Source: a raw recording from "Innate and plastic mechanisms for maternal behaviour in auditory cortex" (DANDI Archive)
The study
Mouse pups away from the nest emit ultrasonic distress calls, and virgin females can learn to retrieve them while co-housed with a mother and litter. The authors imaged calcium in excitatory or inhibitory auditory cortex neurons of female mice during tones, pup calls and tempo-morphed calls, to ask how much call sensitivity is innate and how experience and oxytocin shape it.

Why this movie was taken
It is one of many recordings made before, at and after first retrieval. This C57BL/6 virgin was imaged in vivo 24 h after she first retrieved pups. Prototypical calls (most common interval between syllables) and non-prototypical calls were played; the session name suggests j8a (prototypical), j1a and j3a (non-prototypical). Sound times are not stored. Two-photon imaging, one grey panel: a calcium indicator (type not recorded) in excitatory neurons brightens as calcium rises with firing. About 3.9 frames per s; a 59 s excerpt (raw frames 105-338 of 1220), 3-frame running mean (0.8 s), light smoothing, fixed contrast, gamma 0.7. Motion and bleaching not corrected; no scale; orientation may be rotated or mirrored. Not selected for its content; it may be uneventful.

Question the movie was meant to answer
Do excitatory neurons change in brightness while calls are played, and if so which cells, when and for how long?

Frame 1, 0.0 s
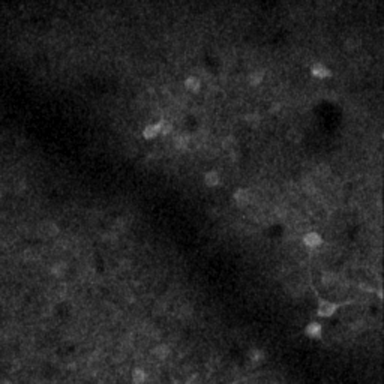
This is a patch of living auditory cortex, probably layer 2/3, in a virgin female who began retrieving pups a day earlier. Its excitatory neurons receive sound-driven input from thalamus and other cortical cells, while local inhibition, unlabelled here, normally keeps their firing sparse and brief. Each spike opens voltage-gated calcium channels, and the indicator reports the calcium that enters. Calcium clears more slowly than the spike, so a burst should appear as a quick rise and a decay of around a second or more. The experiment asks whether calls at the common tempo and at altered tempos drive these cells, and whether they recruit the same ones.

At this moment about a dozen somata stand out from dim neuropil, the mesh of fine dendrites and axons. One multipolar-looking cell has a dimmer centre, consistent with indicator kept out of the nucleus, and extends processes, one running toward a bright neighbour. Brighter, evenly filled somata may be active, but may simply hold more indicator or have it in their nuclei; one frame cannot separate these. The broad dark band is probably the shadow of an overlying blood vessel, so silence there is uninformative. The small dark holes are probably vessels or unlabelled cells. This frame serves as a reference, not a proven resting baseline.

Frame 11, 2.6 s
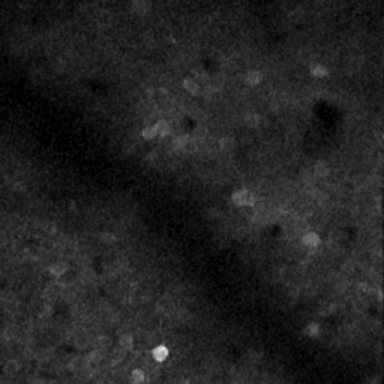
One excitatory neuron beyond the vessel shadow probably fired a burst. It was faint at first, became a brighter rim around a dimmer centre by 0.8 s, and was by far the brightest soma at 1.3 s. It has lost only about a sixth of that by 2.6 s, so its calcium is still high, through slow clearance or continued spiking. Its immediate neighbour barely changed, which fits sparse recruitment, but without sound times this could be spontaneous.

Meanwhile several neurons are clearing calcium from firing at or before the start. The multipolar neuron fades steadily from about 0.5 s, halving in roughly a second and taking its processes with it. The bright soma near it, beside the shadow, halves in about two seconds, and one just beyond the large vessel dims after a brief rise. The tissue slides slightly sideways over these two seconds but its fine background pattern persists, so calcium clearance explains these smooth losses better than a change of focus. Another soma beside the shadow is gone by 0.5 s, too abruptly to assign. The first frame therefore catches several cells in mid-transient and is a poor baseline.

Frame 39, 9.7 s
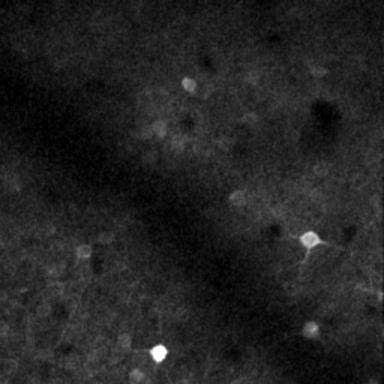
The bright excitatory neuron fires repeatedly rather than simply clearing calcium. It recovers near 3.1 s, dips by 3.8 s, then passes the display limit by about 4.9 s as calcium fills its processes. Its soma is then too bright to grade, but the processes fade by 7.4 s and reappear at 8.4 s, suggesting further bursts. Back-propagating spikes probably open calcium channels along its dendrites. Far beyond the large vessel, another cell gives one short transient that peaks at 4.4 s and halves in about half a second, so single bursts here can be brief.

Between 9.0 and 9.7 s several more cells begin to rise within about half a second of each other. The strongest, across the vessel shadow, becomes a bright rim around a dimmer nucleus with several dendrites. Smaller rises appear in a soma nearer the shadow, one farther away, and one on the opposite side. Nearby somata stay dim and the surrounding tissue keeps its pattern, so this looks like sparse, shared input, possibly a sound, though spontaneous activity could do the same.

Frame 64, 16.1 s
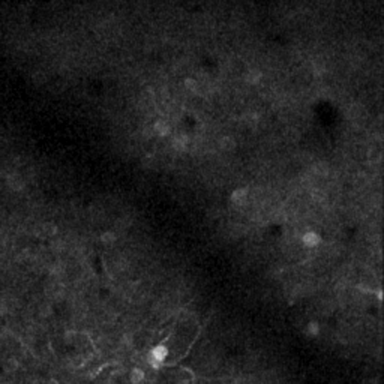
The excitatory neurons that rose together stay active for a few seconds and then clear calcium. The strongest, across the vessel shadow, peaks at 10.0 s. Its dendrites lose about half their signal within roughly a second, but its soma falls only partly, holds a plateau to 13.3 s and then declines. Thin dendrites have more membrane per volume, so they probably extrude calcium faster. The soma's rim-and-nucleus contrast also evens out, perhaps because nuclear calcium lags the cytosol. The plateau suggests renewed firing, because GCaMP6 signals in mouse cortex halve on average within about two seconds (PMC4177405), although the indicator here is unrecorded.

A cell beside a small vessel brightens by 10.8 s, fluctuates to 14.1 s and is nearly gone by 15.1 s. Its partners also fall from about 13.8 s, so shared drive may have ended then. The persistently bright neuron does the opposite, firing a fresh burst from 13.8 s that peaks at 14.6 s.

From about 15.6 to 16.4 s, curving neurites light up around that neuron while its soma dims. The surrounding tissue keeps its pattern, so they are probably calcium-filled dendrites, perhaps of another neuron whose soma lies out of plane.

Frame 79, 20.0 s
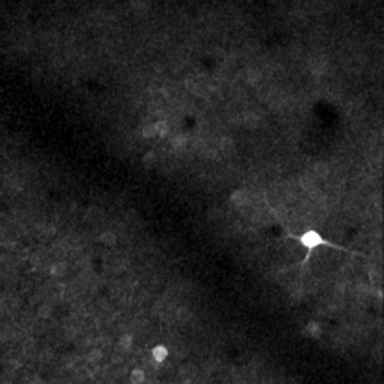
The excitatory neuron across the vessel shadow, probably the strongest member of the earlier shared rise, fires a new burst. Its soma stays dim until about 18.9 s, brightens as a rim around a dimmer nucleus by 19.5 s, then by 20.0 s exceeds the display range as calcium fills several tapering dendrites. Back-propagating spikes probably carry the signal into them. The soma nearer the shadow, which rose with it at 9.7 s, is also beginning to rise at 20.0 s. Both cells stay in view throughout, so focus drift cannot explain the surge. A second joint rise about 10 s after the first could reflect a repeated sound or spontaneous firing.

The persistently bright neuron on the opposite side dims by 18.7 s, then more than triples its signal by 19.7 s, starting within about half a second of the first cell. So quick a rise is probably another burst and may share some drive, while most other somata barely change.

The curving neurites around it are gone by 16.9 s, so their calcium event lasted only about a second, in keeping with fast clearance from thin processes.

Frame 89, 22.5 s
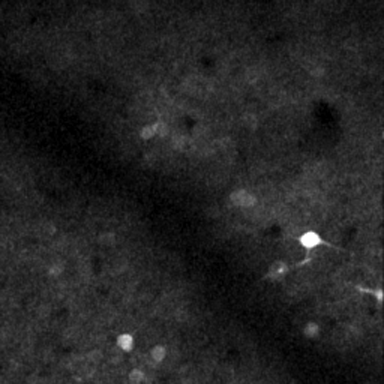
A second excitatory neuron, across the vessel shadow from the saturated one, probably fires a burst. It sits beside the persistently bright cell and was faint until 20.7 s. By 21.2 s its soma is bright and calcium fills a long, straight dendrite. That dendrite is nearly gone by 22.5 s while the soma dims only modestly, again fitting faster clearance in thin processes. The persistently bright neighbour fades meanwhile, so adjacent cells are not rising together.

The saturated neuron is clearing its dendrites: the thinnest fades by about 21.2 s and the others shorten, though its soma is too bright to grade. Its partner nearer the shadow peaks at 20.7 s and then declines. The new burst trails the saturated neuron's by about a second and a half, so a sound could have driven both at different delays, or neither.

Between 22.0 and 22.5 s, a rounded soma below that neuron lights up, with a bright spot and thin processes on both sides, and a neuron at the field edge brightens with its process. The rounded body gains signal while the saturated cell's other dendrites fade, so it is probably a separate cell firing. Their joint appearance and the lower dendrite's changed course leave a small focus shift possible.

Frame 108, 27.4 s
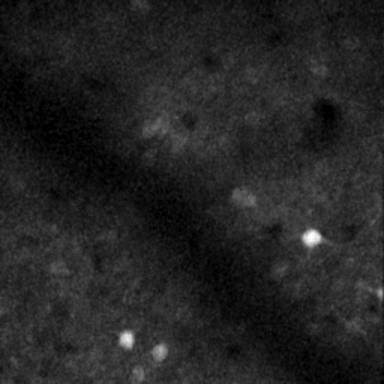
The neuron with the long, straight dendrite probably fires again, and its neighbour follows. Its soma dips at 24.1 s, perhaps exaggerated by a slight slide of the tissue, then at 25.1 s both soma and dendrite are bright; by 27.4 s the dendrite is gone and the soma dimmer. The neighbour, the cell bright early in the movie, is dim until 25.3 s, brightens as a rim by 25.9 s and looks evenly filled by 27.4 s, perhaps as calcium reaches its nucleus. The lag of about a second could reflect connected cells, staggered input or chance.

Across the vessel shadow, the saturated neuron dims below the display limit by 25.1 s, then from about 25.6 s regains brightness and dendrites, peaking near 26.6 s. This burst starts within about a quarter of a second of the neighbour's, so these two may share drive. The rounded soma below it and the field-edge neuron brighten again to about 25 s, then dim while the saturated neuron is rising. That opposite course makes the rounded soma and its bright spot probably a separate cell, not part of the other neuron's dendrite.

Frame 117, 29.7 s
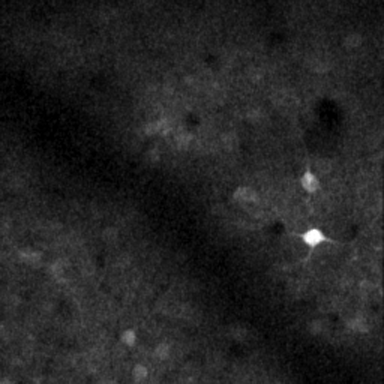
The repeatedly active excitatory neuron fires again, and a second cell probably joins it, while the brain moves. From about 27.2 s the tissue slides sideways by up to a fifth of a soma width and its fine background pattern changes, so the plane has shifted too. The first neuron had been clearing calcium, dimming and losing its dendrite by 28.7 s. It recovers from 28.9 s, and by 29.7 s its soma exceeds the display range and three dendrites are visible, so a burst is likely. A cell between it and the large dark vessel, barely detectable until 28.9 s, is faint at 29.2 s, then bright with a process toward the vessel. This cell was not seen at such strength in the earlier plane, so the movement may account for part of its emergence.

Strong surges of the first neuron near 9.7, 20.0 and 29.7 s suggest repeated drive about every 10 s, perhaps a sound, but its burst near 26 s breaks that pattern.

Across the shadow, the lagging pair fades without rising again, so any shared drive has not visibly recruited them, though the shift may deepen their loss.

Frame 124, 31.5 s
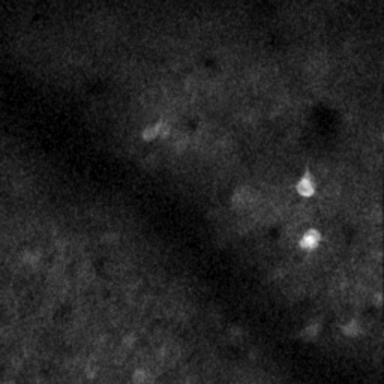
The repeatedly active excitatory neuron is probably past the peak of its burst and clearing calcium, while the cell nearer the large vessel stays high. The first neuron's soma is saturated with three dendrites until about 30.2 s. Its processes then shrink, and by 31.5 s only stubs remain and the soma has dropped enough to show uneven internal signal. The second soma, evenly filled at first, dips near 30.8 s, then becomes a bright rim around a dimmer centre and brightens by about half by 31.5 s. Its single tapering process toward the vessel gives it a pyramidal look. It may have kept spiking.

Movement clouds both readings. The sideways slide is greatest at 30.7 s, about a quarter of a soma width, and mostly reverses by 31.5 s. The fine background pattern still differs from before, so the depth has not recovered. The pale soma blurs, somata across the shadow fade, and an elongated profile beside the shadow and two somata near the field edge sharpen. The rim, the dendrite loss and the second cell's late gain could therefore partly reflect a new slice through each cell.

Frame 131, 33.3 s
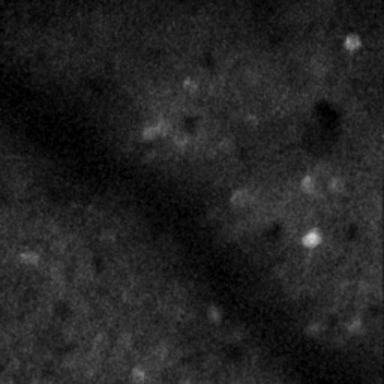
The two excitatory neurons that rose together now part ways. The pyramidal-looking cell loses its process by about 32.3 s and falls from a bright rim to a faint soma by 33.3 s, halving in about 1.5 s. The tissue's sideways position is nearly steady over this time, so calcium clearance probably explains most of the loss, though the imaged depth still differs from earlier and its outline narrows. The repeatedly active neuron brightens slightly near 32.3 s, then dims by about a third by 33.3 s. That small gain is weak evidence for another burst.

Beyond the large vessel, a different neuron probably begins firing. It is faint at 32.0 s and keeps brightening to 33.3 s, when its soma is clear and a short process is faintly visible. Its position matches the cell with the brief transient at 4.4 s. Several other small somata also emerge in the altered plane, but they stay dim, so this stronger, continuing rise favours calcium entry. It comes about 3 s after the pair's surge, so a shared trigger is doubtful.

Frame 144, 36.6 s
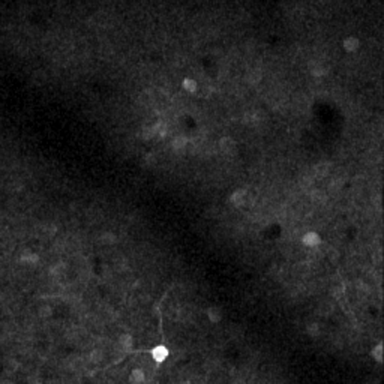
Active calcium entry passes between excitatory neurons one after another, not in a shared volley. The neuron beyond the large vessel keeps most of its gain until about 35.5 s, then fades, consistent with calcium clearance after sustained firing. The repeatedly active neuron also dims without a clear new burst. Nearer the small vessels, the soma that joined the shared rise at 9.7 s brightens from 33.8 s, peaks near 35.6 s, and is falling by 36.6 s.

Across the shadow, the neuron that was persistently bright early in the movie returns. Lost from view at 33.3 s, it is barely detectable at 35.6 s, a rim around a dimmer nucleus at 36.1 s, and beyond the display range at 36.6 s. Calcium now fills branching dendrites, probably through back-propagating spikes. The soma beside it changes little, so strong firing is likelier than focus movement alone.

The plane does shift in this interval: the background pattern returns to its earlier form between about 35 and 36.5 s, as the pyramidal-looking cell and its neighbour vanish and faint neurites and a field-edge soma emerge. Even so, the staggered rises give little sign of one common trigger.

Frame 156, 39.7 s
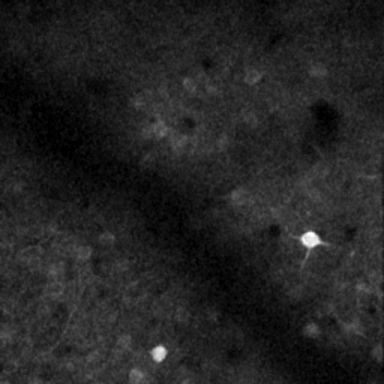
The repeatedly active excitatory neuron probably fires another burst. Its soma holds a moderate level until 38.1 s, brightens with dendrites visible by 38.7 s, and nears the display limit with three processes by 39.7 s. Its strong surges now fall near 9.7, 20.0, 29.7 and 39.7 s. This strengthens the case for drive arriving about every 10 s, such as a repeated sound, although spontaneous rhythmic firing remains possible. Its pyramidal-looking partner from 29.7 s does not reappear. Any such drive may recruit different cells on different occasions, or that cell may simply lie out of focus now that the earlier plane has returned.

The soma nearer the shadow, which had joined the surges at 9.7 and 20.0 s, rises from 37.1 to 37.6 s and then fades. It now leads by about a second, so the two are not locked together.

Across the shadow, the other burst is clearing: calcium leaves the side dendrite by about 38.4 s, the ascending one by 38.7 s, and the soma drops clearly by 39.7 s. Faint neurites that emerge late probably belong to other cells, since the tissue around them keeps its pattern.

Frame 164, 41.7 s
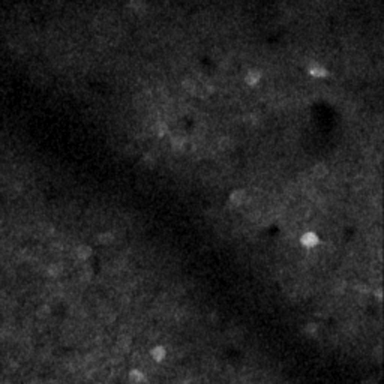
The repeatedly active excitatory neuron has passed the peak of its burst and is clearing calcium. Its soma stays near the display limit until about 39.9 s and then falls steadily, halving in about 1.5 s. Its dendrites halve in under a second, again faster than the soma. The neuron across the shadow that fired at 36.6 s also keeps dimming.

Two other neurons rise in turn. One near the small vessels brightens from about 39.8 s, peaks near 40.5 s, then declines. Another, just beyond the large vessel, stays faint until 41.2 s, then brightens unevenly. The tissue keeps its pattern, which favours firing. Neither is one of the cells active at 33 to 36 s, which lie nearby: the second sits where a soma was bright at the start of the movie, and the first had been dim. Activity therefore moves to new cells in the same neighbourhood. The first could share the roughly 10-second drive at a delay of about one and a half seconds; the second starts about three seconds after the surge and is harder to attribute to it.

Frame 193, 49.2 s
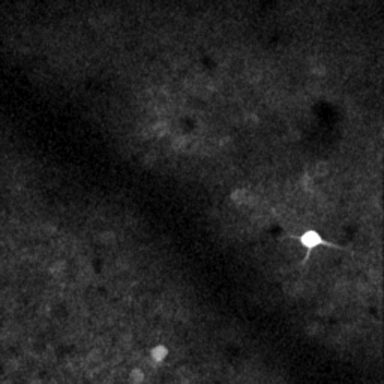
The repeatedly active excitatory neuron clears its last burst and then fires again. Its soma dims steadily until 45.6 s and is still low at 46.6 s. By 47.9 s it is bright with three calcium-filled dendrites, and at 49.2 s it remains beyond the display range. This fifth surge begins about 46.9 s, nearly nine seconds after the fourth began, so the spacing is recurrent but not strict. A repeated sound could drive it, though an intrinsic or network rhythm remains possible.

Across the vessel shadow, the neuron that fired at 36.6 s probably fires twice: modestly from about 42.5 s, then strongly by 46.6 s, filling ascending and side dendrites. By 49.2 s these are gone and its soma is much dimmer. This burst leads the repeatedly active cell's by about half a second, whereas at 25.6 s the two began together and at 36.6 s it fired alone, which argues against a fixed relation. Around 47.9 s curving neurites appear near it along some of the paths seen at 16.1 s, so the same dendrites may be refilling with calcium.

The two neurons near the vessels fade, with small rebounds near 44 s. A faint patch between the active cell and the large vessel could be the pyramidal-looking partner, but is too weak to call.

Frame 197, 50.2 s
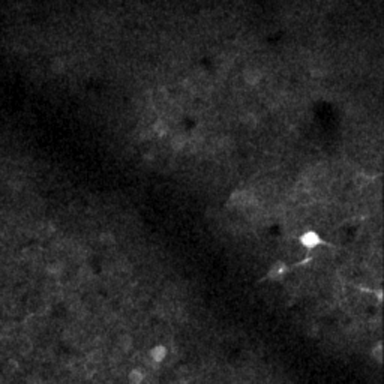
The repeatedly active excitatory neuron stays heavily loaded with calcium while other cells near it probably fire. Its soma remains beyond the display range, with a slightly smaller saturated area, and its side processes shorten, so clearance has probably begun. Meanwhile, from 49.7 s, the rounded soma below it brightens about sevenfold, with its bright spot, a process reaching toward the active cell's lower dendrite and a thin process on the far side. The field-edge neuron, a partial soma farther along that edge and some fine neurites brighten at the same time.

Most of the surrounding tissue keeps its pattern, so a large change of focus is unlikely, and the rounded soma rises while the active cell's side dendrites fade. It is therefore probably a separate neuron firing. A similar group appeared at 22.0 to 22.5 s, also two to three seconds after the active cell's surge began, so these cells may share a late input. Their near-simultaneous appearance still allows a small shift in depth, and two occasions are too few to establish a delay.

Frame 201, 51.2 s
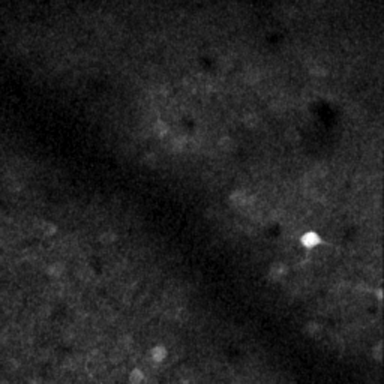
The repeatedly active excitatory neuron is probably just starting to clear calcium from its fifth surge, while the cells that lit up below it clear theirs. Its soma stays near the display limit, with slight internal unevenness returning by 51.2 s. Its lower dendrite fades steadily and its side process only slightly, with no sign of a new burst.

The rounded soma and its bright spot lose more than half their signal between 50.4 and 51.2 s, and its thin outer process is gone by about 50.7 s, leaving a dim disc that is still brighter than before. The field-edge neuron and the neurites dim more slowly or by different amounts. The surrounding tissue keeps its pattern, so clearance after short bursts is likelier than a return of focus, although a small shift would add to the loss. Across the shadow, the neuron that fired before this surge keeps dimming and its neighbour is steady, so the surge itself has not visibly recruited them.

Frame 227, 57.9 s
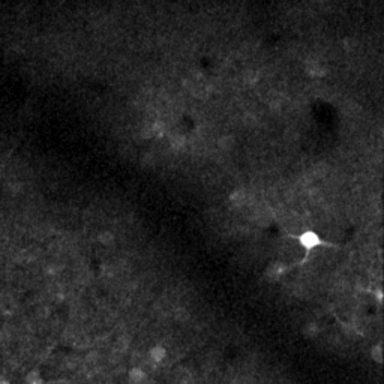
The repeatedly active excitatory neuron probably fires two more bursts. Its soma clears to a moderate level by 53.5 s, surges with three dendrites by 54.5 s, decays through 56.8 s, then exceeds the display range at 57.9 s with its lower dendrite filled. The last surge begins about 10 s after the one at 46.9 s, but the 54.5 s burst falls between, as the one near 26.6 s did. Any periodic drive is therefore loose and overlaid by additional firing.

Across the vessel shadow, one of the pair brightens as a rim with a faint ascending dendrite at 55.6 s and is dim again by 56.8 s, a brief burst starting about a second after the intermediate surge. Its neighbour barely changes.

The field-edge neuron brightens strongly to 53.2 s and again from about 56 s. The rounded soma is dim at 53.2 s, so the two need not fire together and one shift of focus cannot account for both. The rounded soma brightens modestly from 56.1 s, while the active cell is still dimming, and again at 57.9 s. Neurites emerging at 57.9 s may be calcium-filled dendrites of other cells.

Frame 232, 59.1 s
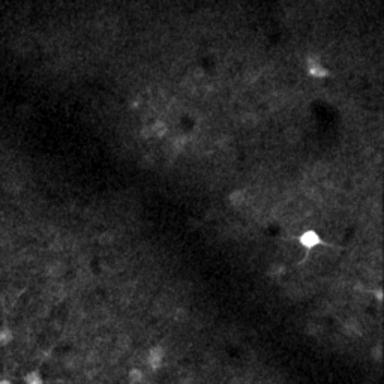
The excitatory neuron just beyond the large vessel probably begins another burst. It is faint at 57.9 s and brightens steadily through 59.1 s, most strongly at one end, while the surrounding tissue keeps its pattern, favouring calcium entry over focus movement. Its position matches the cell bright at the start and active near 41.5 s, not the more distant one that fired at 33.3 s. Both later rises follow surges of the repeatedly active neuron, but by about three seconds and then about one, and no rise followed the 49.2 s surge, so a fixed late response to shared drive is not supported.

The repeatedly active neuron stays saturated, so its somatic calcium cannot be graded. Its lower dendrite shortens and the rounded soma with its bright spot fades, probably through clearance. Across the vessel shadow, fine neurites light up by 58.4 s and mostly fade by 59.1 s, some along paths seen at 16.1 and 47.9 s, so this is probably a brief dendritic calcium event. A soma at the far edge also brightens strongly from about 57.9 s.

Firing remains sparse and staggered; without sound times, none of it can be called a call response.

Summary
Excitatory auditory cortex neurons receive thalamic and cortical input. When they spike, calcium enters the soma and often the dendrites, then clears over seconds. In this virgin, 24 h after first retrieval, firing looked sparse and mostly staggered. Two neurons dominated. One, moderate at 0.0 s, was the strongest member of a shared rise at 9.7 s and surged near 20.0, 29.7, 39.7, 47 to 49 and 57.9 s, with extra bursts near 26 and 54.5 s. A soma near it joined the first two surges. The other, across the vessel shadow, burst near 1.3, 3.1, 4.9, 14.6, 19.7, 26.4, 36.6, 43, 46.9 and 55.6 s, sometimes with the first and sometimes alone. Its neighbour fired only from about 21 to 29 s. Saturation hides the size of the largest bursts.

The tissue moved once in a way that changed the plane, from about 27 to 36 s, when a pyramidal-looking cell appeared. Elsewhere the background pattern was stable, so most appearances and losses probably reflect calcium.

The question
Partly. Excitatory neurons clearly change brightness, but this movie cannot show that calls caused it. The best evidence is the repeatedly active neuron, moderate at 33.3 s but saturated with calcium-filled dendrites at 20.0, 49.2 and 59.1 s, while most neighbours stay dim. Its six main surges begin 8.7 to 10.4 s apart and stay high for about one to several seconds; saturation prevents exact durations. This would fit repeated sounds, but also spontaneous rhythm, and two extra bursts break it. In another recording of the same field that day, with prototypical calls, what appears to be the same cell surged at about 6, 18 and 45 to 47 s, without a 10 s pattern. Other cells brighten for roughly one to six seconds at varying delays. Without sound times, calls and their tempos cannot be assigned, and effects of retrieval experience or oxytocin cannot be judged.

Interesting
1. One neuron surges about every 9 to 10 s, with bursts between. It could be sound-driven or part of a slow spontaneous rhythm. Sparse layer 2/3 auditory neurons can burst reliably to learned sounds (PMC7459331), but nothing here shows that this is one. Confidence in the recurrence is moderate, in its cause low. Align the full recording with the stimulus log, compare silent periods, and test jittered sound intervals.

2. Calcium leaves dendrites before somata. After the 39.7 s burst the repeatedly active cell's dendrites halve in 0.5 to 0.8 s and its soma in about 1.5 s. Thin processes may extrude calcium faster, allowing dendrites to follow separate bursts that blur together in the soma. Confidence is moderate, because saturation and indicator binding distort decay. Test with volumetric imaging at lower gain and a known indicator.

3. Curving neurites near the second dominant cell light up for about a second at 16.1 s and, more weakly, along some of the same paths at 47.9 and 58.4 s, while the tissue around them keeps its pattern. They may be dendrites of a neuron whose soma is out of plane. Confidence is low to moderate, because small depth shifts are hard to exclude. Image a volume with a calcium-independent structural marker.

